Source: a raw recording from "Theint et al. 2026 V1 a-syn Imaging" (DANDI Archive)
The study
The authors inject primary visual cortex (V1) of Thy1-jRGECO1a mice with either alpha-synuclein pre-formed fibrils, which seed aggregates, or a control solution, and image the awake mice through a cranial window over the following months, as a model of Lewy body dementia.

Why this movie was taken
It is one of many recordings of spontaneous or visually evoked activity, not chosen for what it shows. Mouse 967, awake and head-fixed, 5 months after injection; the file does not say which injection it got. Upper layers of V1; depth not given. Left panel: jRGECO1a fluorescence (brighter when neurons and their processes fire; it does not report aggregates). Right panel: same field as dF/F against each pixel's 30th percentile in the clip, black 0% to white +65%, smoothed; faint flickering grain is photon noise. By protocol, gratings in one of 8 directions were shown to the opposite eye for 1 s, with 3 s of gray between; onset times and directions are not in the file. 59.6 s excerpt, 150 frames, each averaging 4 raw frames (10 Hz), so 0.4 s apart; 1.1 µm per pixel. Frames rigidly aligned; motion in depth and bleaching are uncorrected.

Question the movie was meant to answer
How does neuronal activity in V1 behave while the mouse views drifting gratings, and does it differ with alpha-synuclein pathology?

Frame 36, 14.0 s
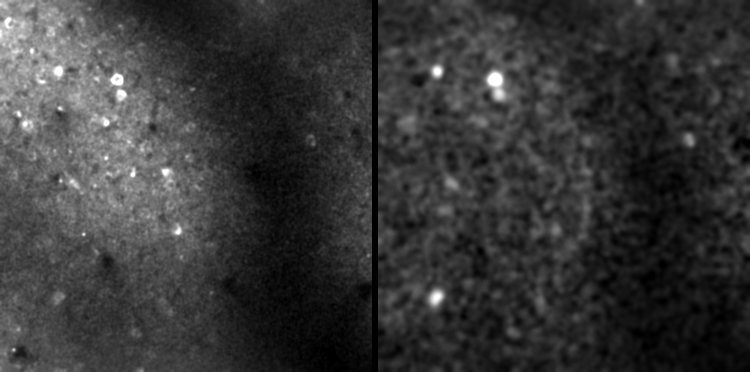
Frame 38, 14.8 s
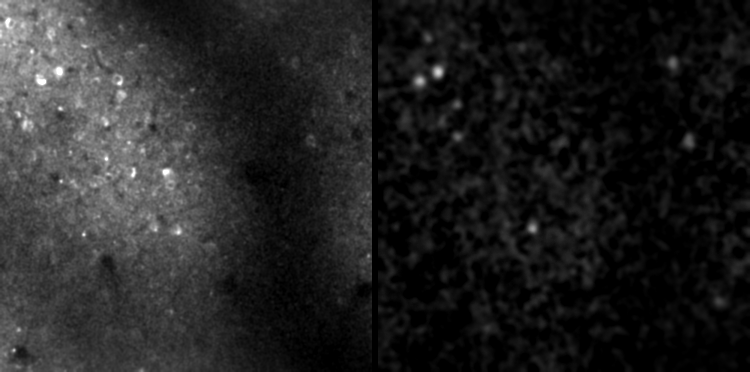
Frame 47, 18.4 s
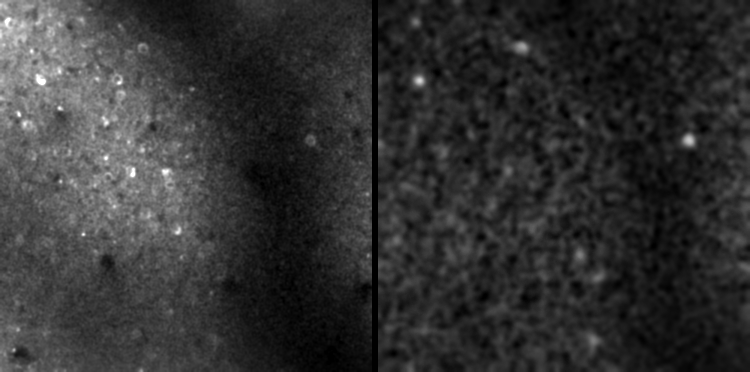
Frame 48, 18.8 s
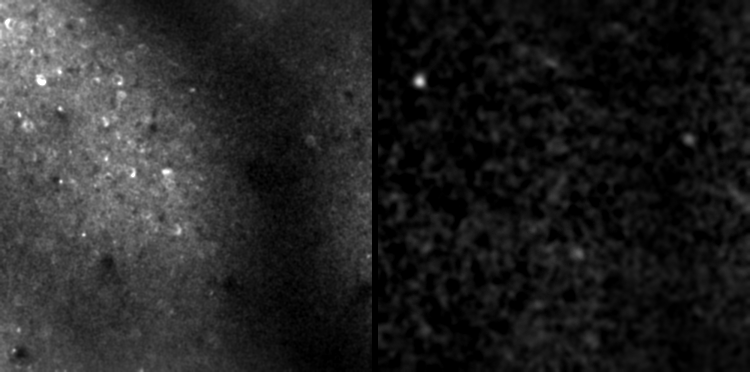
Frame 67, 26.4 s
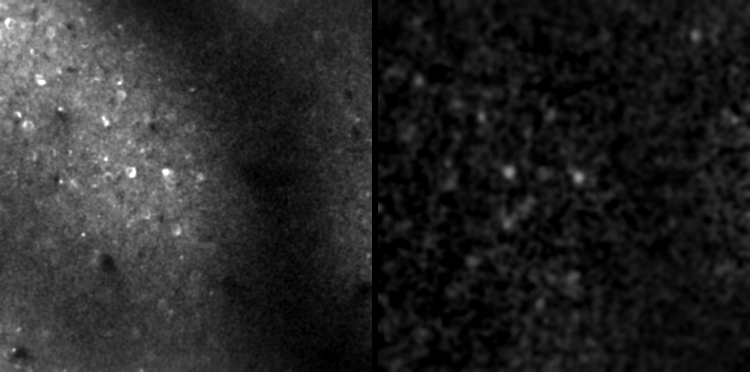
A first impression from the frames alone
One neuron fires mainly in the network lulls, and its flares fall near one phase of a 4 s cycle. Seen: this soma stands above baseline when almost everything else is below it (11.6, 51.6-52.0, 59.6 s; faintly 22.0 and 56.0 s). It is intense at 35.6 s, just after the 35.2 s lull, and also active at 27.2, 39.6 and 47.6 s. The times 11.6, 35.6, 39.6, 47.6, 51.6 and 59.6 s all have the same remainder modulo 4.0 s, and 27.2 s is one frame earlier. The grating protocol repeats every 4 s. The notes remark on its independence in single lulls, but the summary does not draw out a consistent lull preference or phase. Inference: the neuron may prefer gray or grating offset, be released when shared drive or inhibition ebbs, or be anticorrelated with arousal. Cells suppressed by contrast or negatively correlated with arousal are known in mouse V1, so the type may not be new. Against this: 32.8 and 56.8 s are exceptions about 1.2 s later in the cycle, 22.0 s is out of phase, several cycles are skipped, the cell was picked after the fact from many, and a small depth shift during lulls could bring it into focus.

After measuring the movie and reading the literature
One V1 neuron flares around network lulls
In one minute of recording from an awake mouse shown moving stripes, all 12 flares of one visual-cortex neuron came during or within 0.8 seconds after a dim spell of the whole field (61% of moments do so by chance), and 7 of the 12 fell at one point of the four-second stimulus cycle.

First, what could not be tested: there is no stimulus log, pupil, running or depth record, so the cause is open. One test also came out against the claim: with neuropil subtraction, and correction for both 103 cells and choice of lag, the lull link is not significant (p 0.067).

What is seen is one real soma with 12 calcium events in a minute. All 12 peak in, or within 0.8 s after, a frame among the dimmest 30%, where chance is 61% (shift p 0.007, window post hoc). Only 7 of 12 peaks lie in such frames themselves (p 0.081), and the cell is near baseline in 6 of the 15 dimmest. 'Fires mainly in lulls' therefore narrows to 'fires in or just after them'. The delay of 0.4-0.8 s holds in the raw trace and with the mean cycle removed (family-wise p 0.027 each), and its sign is the same in both halves.

Seven of 12 events share the 3.6 s point of a 4 s cycle. That cycle appears in field brightness here and in 3 of 3 other grating movies, and in 0 of 2 spontaneous ones, so it is very probably the gratings. The cell's locking passes correction (q 0.019 of 103), but five events are off phase, Rayleigh p is only 0.045, and 5.1 s fits the cell better.

Could processing have made this? The trace comes from the left fluorescence panel, not the percentile-based dF/F panel. Averaging four raw frames limits timing to 0.4 s, but cannot create the cycle, since spontaneous movies processed alike lack it. Neuropil subtraction does create most of the zero-lag opposition. Nearby texture seemed to follow the cell (r 0.34), but that was its own halo (r 0.03 beyond 20 px); a slight focus change could still go unseen. The 60 s excerpt, 15 cycles of a 150 s recording, and picking the cell by eye may flatter it.

The likeliest reading, about 50%, is a stimulus-inhibited or offset cell. An early onset cell remains possible: the sharpest field rise, at 2.4 s in 15 of 15 cycles, could be grating onset or offset. Such cells are known. The nearest paper opened, PMC13496207, finds 17-43% of excitatory cells in medial visual cortex stimulus-inhibited, depending on paradigm; PMC10849505 describes gray-period cells in V1. Locked cells opposed to the field also occur in 3 of 3 other grating movies. Left as new is one cell's lag behind field dips beyond the mean cycle, with no counterpart in 5 other movies. The source paper could not be read and the injection is unknown, so nothing bears on alpha-synuclein.

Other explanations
1. Early grating-onset responder (about 20%). For: the field rises from 3.6 to 0.8 s and most locked cells peak later. Against: the rise begins by 3.2 s. Untestable without the stimulus log.
2. State-linked cell, opposed to arousal or shared drive independent of gratings (about 15%). For: lagged correlation persists after fold removal (-0.31, -0.36; family-wise p 0.027); 5.1 s period. Against: phase q 0.019. No pupil or running data.
3. Chance pick of an irregularly active cell (about 12%). For: chosen after the fact, Rayleigh 0.045, p 0.067 with lag correction, window post hoc. Against: p 0.027 raw and fold-removed, same sign in both halves.
4. Axial motion or subtraction artefact (about 3%). For: zero-lag opposition depends on subtraction; focus test weak. Against: lagged link stronger than -0.3 in raw trace; texture link is the cell's own halo.

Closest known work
PMC13496207 (opened, passages), nearest: L2/3 two-photon imaging in medial visual cortex and PPC during passive repeated audio-visual gratings. Stimulus-inhibited 'ramp-up' neurons, 17-24% of visual-area excitatory cells in the main paradigms and 43% with 3-7.5 s intervals, rise until the next stimulus. Same: activity when the driven majority has subsided. Differs: area PM/PPC, 0.2 s stimuli with sound, known timing, trial-averaged ramps.
PMC10849505 (opened, passages): V1 L2/3 cells active about 300 ms after gray onset, and others ramping to the end of gray, present before training. Differs: 800 ms gray; no relation to field lulls in the passages read.
PMC5519560 (abstract only): gratings drive V1 neuropil. PMC6557841 (abstract only): coupling to the network varies with cell subtype in V1. PMC8643497 (abstract only): circuit dysfunction after alpha-synuclein seeding.
Left as new: only that one such cell, under unlabelled conditions, also follows dips of field brightness by 0.4-0.8 s beyond the average cycle.

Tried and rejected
- Zero-lag mirror of the field: not kept (raw r +0.09).
- 'Only locked cell in the trough': withdrawn (1 of 33 in one run, 3 of 39 in another).
- p 0.007 as the headline for the lull link: withdrawn, since the lags were chosen first; replaced by 0.027-0.067.
- Focus shift: the nearby texture link (gain r 0.34) was the cell's halo; five spots |r| up to 0.23. A sub-pixel focus change could be missed.
- Saturation: none.
- Same cell at 1 and 6 months: not found.
- Grating onset from the field: ambiguous.
- Not possible here: stimulus log, pupil or running, depth stack, remaining 90 s of the recording.

